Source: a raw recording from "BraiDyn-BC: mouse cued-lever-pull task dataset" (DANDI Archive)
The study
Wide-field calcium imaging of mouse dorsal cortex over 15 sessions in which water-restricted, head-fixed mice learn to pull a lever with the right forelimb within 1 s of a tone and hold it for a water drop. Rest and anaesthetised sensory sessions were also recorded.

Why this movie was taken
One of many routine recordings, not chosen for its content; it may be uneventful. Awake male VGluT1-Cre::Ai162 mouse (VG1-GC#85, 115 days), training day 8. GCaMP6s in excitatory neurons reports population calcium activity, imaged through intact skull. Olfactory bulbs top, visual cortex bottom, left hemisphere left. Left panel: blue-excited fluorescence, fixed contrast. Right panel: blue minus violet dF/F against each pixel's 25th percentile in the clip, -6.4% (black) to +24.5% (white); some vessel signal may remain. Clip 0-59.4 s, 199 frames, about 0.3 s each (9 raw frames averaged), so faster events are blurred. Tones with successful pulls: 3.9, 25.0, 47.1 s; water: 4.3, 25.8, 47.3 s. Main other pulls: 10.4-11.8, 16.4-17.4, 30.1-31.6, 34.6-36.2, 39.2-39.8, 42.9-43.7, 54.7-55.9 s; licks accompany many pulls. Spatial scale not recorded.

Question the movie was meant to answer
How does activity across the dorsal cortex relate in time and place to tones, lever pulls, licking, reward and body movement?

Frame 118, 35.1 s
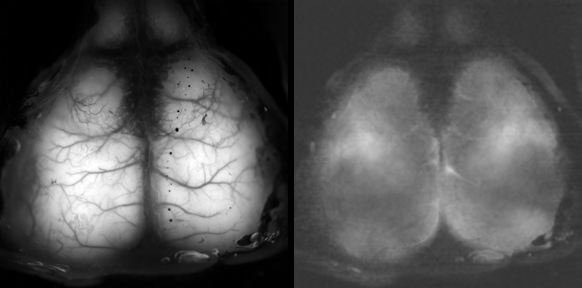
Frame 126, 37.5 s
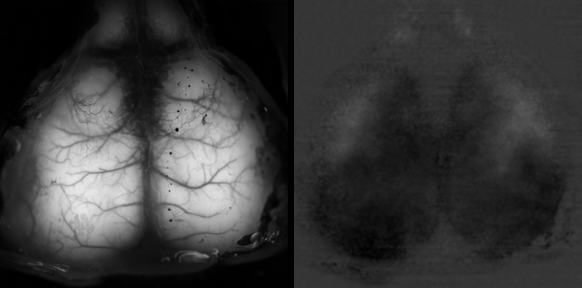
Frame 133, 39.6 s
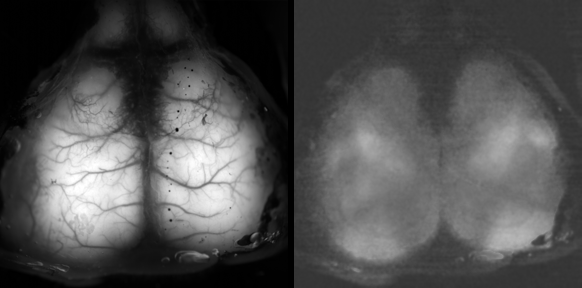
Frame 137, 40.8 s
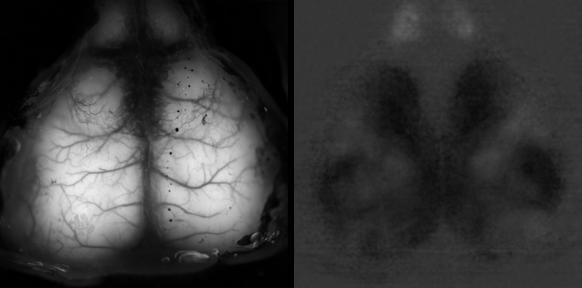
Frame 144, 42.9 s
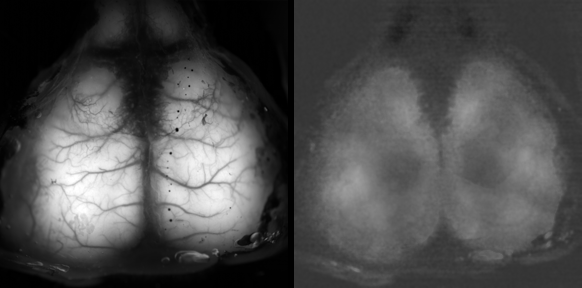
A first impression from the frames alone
The 'whisker-frontal' network of the notes may be two networks: a frontal-barrel pair and a full midline-visual system. Seen: at 13.5 and 54.3 s discrete lateral patches pair with medial frontal cortex. At 54.3 s the bright band beside the midline stops about halfway back. At 33.9 and 39.0 s the lateral patches are weak, but the midline band runs back through retrosplenial into visual cortex, while limb maps are dark. 59.4 s looks like a mixture. The notes and summary treat these as one network. Established: mice have a whisker sensory-motor circuit and a separate midline network resembling a default mode. Inference: the lull may pass through distinct whisking and midline states, and pooling them could hide which one predicts a pull.

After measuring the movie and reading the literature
Two known cortical networks alternate between lever pulls
Between lever pulls, the mouse's whisker area lights up with a spot in frontal cortex while the strip along the brain's midline often follows its own course, so they are not one fixed network, which earlier mouse studies would lead one to expect, and neither was shown to foretell the next pull.

Not tested, or against the idea, first: whiskers and pupil are not in these clips, so 'whisking' and 'default-mode' states remain labels; and across 27 uncued pulls neither network reliably predicted the pull.

What is seen is sound. At 13.2-13.5 s and 38.4 s a lateral patch, probably barrel cortex, brightens with a medial frontal spot while the posterior midline stays dark. At 33.3-33.6 s cingulate and retrosplenial cortex rise while the barrel patch is about 5% below baseline. The cited 33.9 s frame is a mixture: subtracting decay exposes a new frontal-barrel burst. None of the four cited frames passes a strict either-or criterion; 4 barrel-only and 2 retrosplenial-only frames do.

The stated refuter was a fixed ratio once decay is modelled. It fails in 6 of 6 clips from 4 mice: with a short linear filter retrosplenial activity predicts only 6-33% of held-out barrel variance, and the remainder is shared by the hemispheres (0.66-0.93), unlike simulated single sources (0.10-0.25). Frontal-barrel pairing is clear in 5 of 6 clips. The signals are still correlated, and co-active frames are common, especially under anaesthesia.

Could the processing have made it? Averaging nine raw frames hides sequences shorter than 0.3 s but would mix, not separate, networks. Light scatter would also blur them together. The per-pixel 25th-percentile baseline shifts levels, not correlations. The blue-only panel shows both patterns, so violet subtraction did not create them, though residual blood flow is not excluded. Seed maps used global-signal removal and are illustration only. A 59 s excerpt per clip limits the pull tests.

The interpretation goes too far in three ways. Visual cortex usually follows the midline but sometimes departs. Frontal and cingulate cortex join both patterns. Held-out fits favour three or more components, not two. A march from frontal-barrel to midline to pull is suggested twice, but correlations peak at zero lag. The split under anaesthesia suggests intrinsic organisation may be enough; that is inference.

The data paper, as far as read, lacks this contrast. The literature makes it expected: barrel-motor consensus networks (nearest), separate retrosplenial and visual motifs, separate retrosplenial components awake and anaesthetised.

Conclusion: a correct warning against pooling, an ordinary finding, and an open, unsupported question about which network precedes a pull.

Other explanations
1. One network with area-specific GCaMP decay (the stated refuter). Against: R2 0.06-0.33 for barrel from RSC with bilateral residuals 0.66-0.93, versus synthetic single sources at 0.60-0.93 and 0.10-0.25, in 6 of 6 clips. About 2%. The test assumes linear decay.

2. Blood-flow, sinus or motion artefact. For: midline vessels flash at pull onsets, correction is imperfect, and bilateral residuals could be vascular. Against: the midline pattern fills cortex beside the vessels, is seen in blue-only frames, and recurs at rest and under anaesthesia. Blue-only frames still carry blood-flow signal, so this is not excluded. About 5% as main cause.

3. One travelling event: frontal-barrel, midline, pull. For: frames 129-132 and 182-184. Against: lag correlation peaks at zero in 6 of 6 clips, and midline comes first at 112-113. Sequences shorter than the 0.3 s frame cannot be tested. About 7% as a general rule.

4. Static intrinsic networks, not behavioural states. For: present under anaesthesia, where right-side stimuli were also given. About 60% as sufficient.

5. Different pre-pull meaning of the two networks. RSC minus barrel p 0.51, n=27. Not supported, low power.

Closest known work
Nearest opened: PMC5328594 (passages). Same: barrel cortex links bilaterally with motor cortex as a 'consensus network'; diverse spontaneous motifs in awake and anaesthetised mice. Differs: spike-triggered maps, no pull task, no barrel-versus-midline test. It cites Mohajerani 2013 and Vanni & Murphy 2014, neither openable.

PMC12871110 (passages). Same: separate retrosplenial, visual and parietal-retrosplenial motifs; some associative motifs active 1 s before movement. Differs: Shank3 comparison, spontaneous movement.

PMC11116703 (passages). Same: retrosplenial components separate from somatosensory, motor and visual, awake and anaesthetised. Differs: no behaviour link.

PMC10592480 (passages). Same: resting fluctuations that decouple anterior from posterior cortex. Differs: anterolateral frontal; warns of midline motion artefact.

PMC9671502 (passages). Same: self-initiated pulls decoded from area components. Differs: limb cortex most informative.

PMC13738511 (only about 2,000 characters available). Rest-derived rotational mode whose phase at the cue predicts pulling; spatial form unread.

Left as new: only the same separation shown in this dataset's lulls. That is a local application, not a new phenomenon.

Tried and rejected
- Pull prediction, 27 uncued pulls in 5 awake clips, decay-corrected: barrel p 0.18, frontal 0.08, cingulate 0.11, RSC 0.20. Main alone: barrel 0.027 and cingulate 0.029 (n=8), not repeated in the other four (0.58, 0.38).
- Fixed order barrel then RSC: zero-lag peak in 6 of 6.
- Exactly two components: not supported.
- Anaesthesia as an expected absence: failed.

Measurements against the separation:
- Co-active frames equal or exceed each single type in several clips (barrel-only/RSC-only/both): other mice 4/2/5 and 3/3/2, same mouse day 2 3/3/4, anaesthetised 4/4/18; main 4/2/2, rest 16/17/6.
- RSC from barrel reaches R2 0.42 under anaesthesia.
- Frontal-barrel is itself not one source: residuals are bilateral at 0.46-0.83.
- The frontal-barrel advantage over barrel-RSC is not significant in rec_16130983 (interval -0.04 to 0.44).
- Seed maps used global-signal removal, which forces negative values; they are illustration only. Checks did not remove it.

Correction: my first draft said the two RSC-only frames lay near small pulls and were visible only after decay correction; I had not checked this and withdraw it.

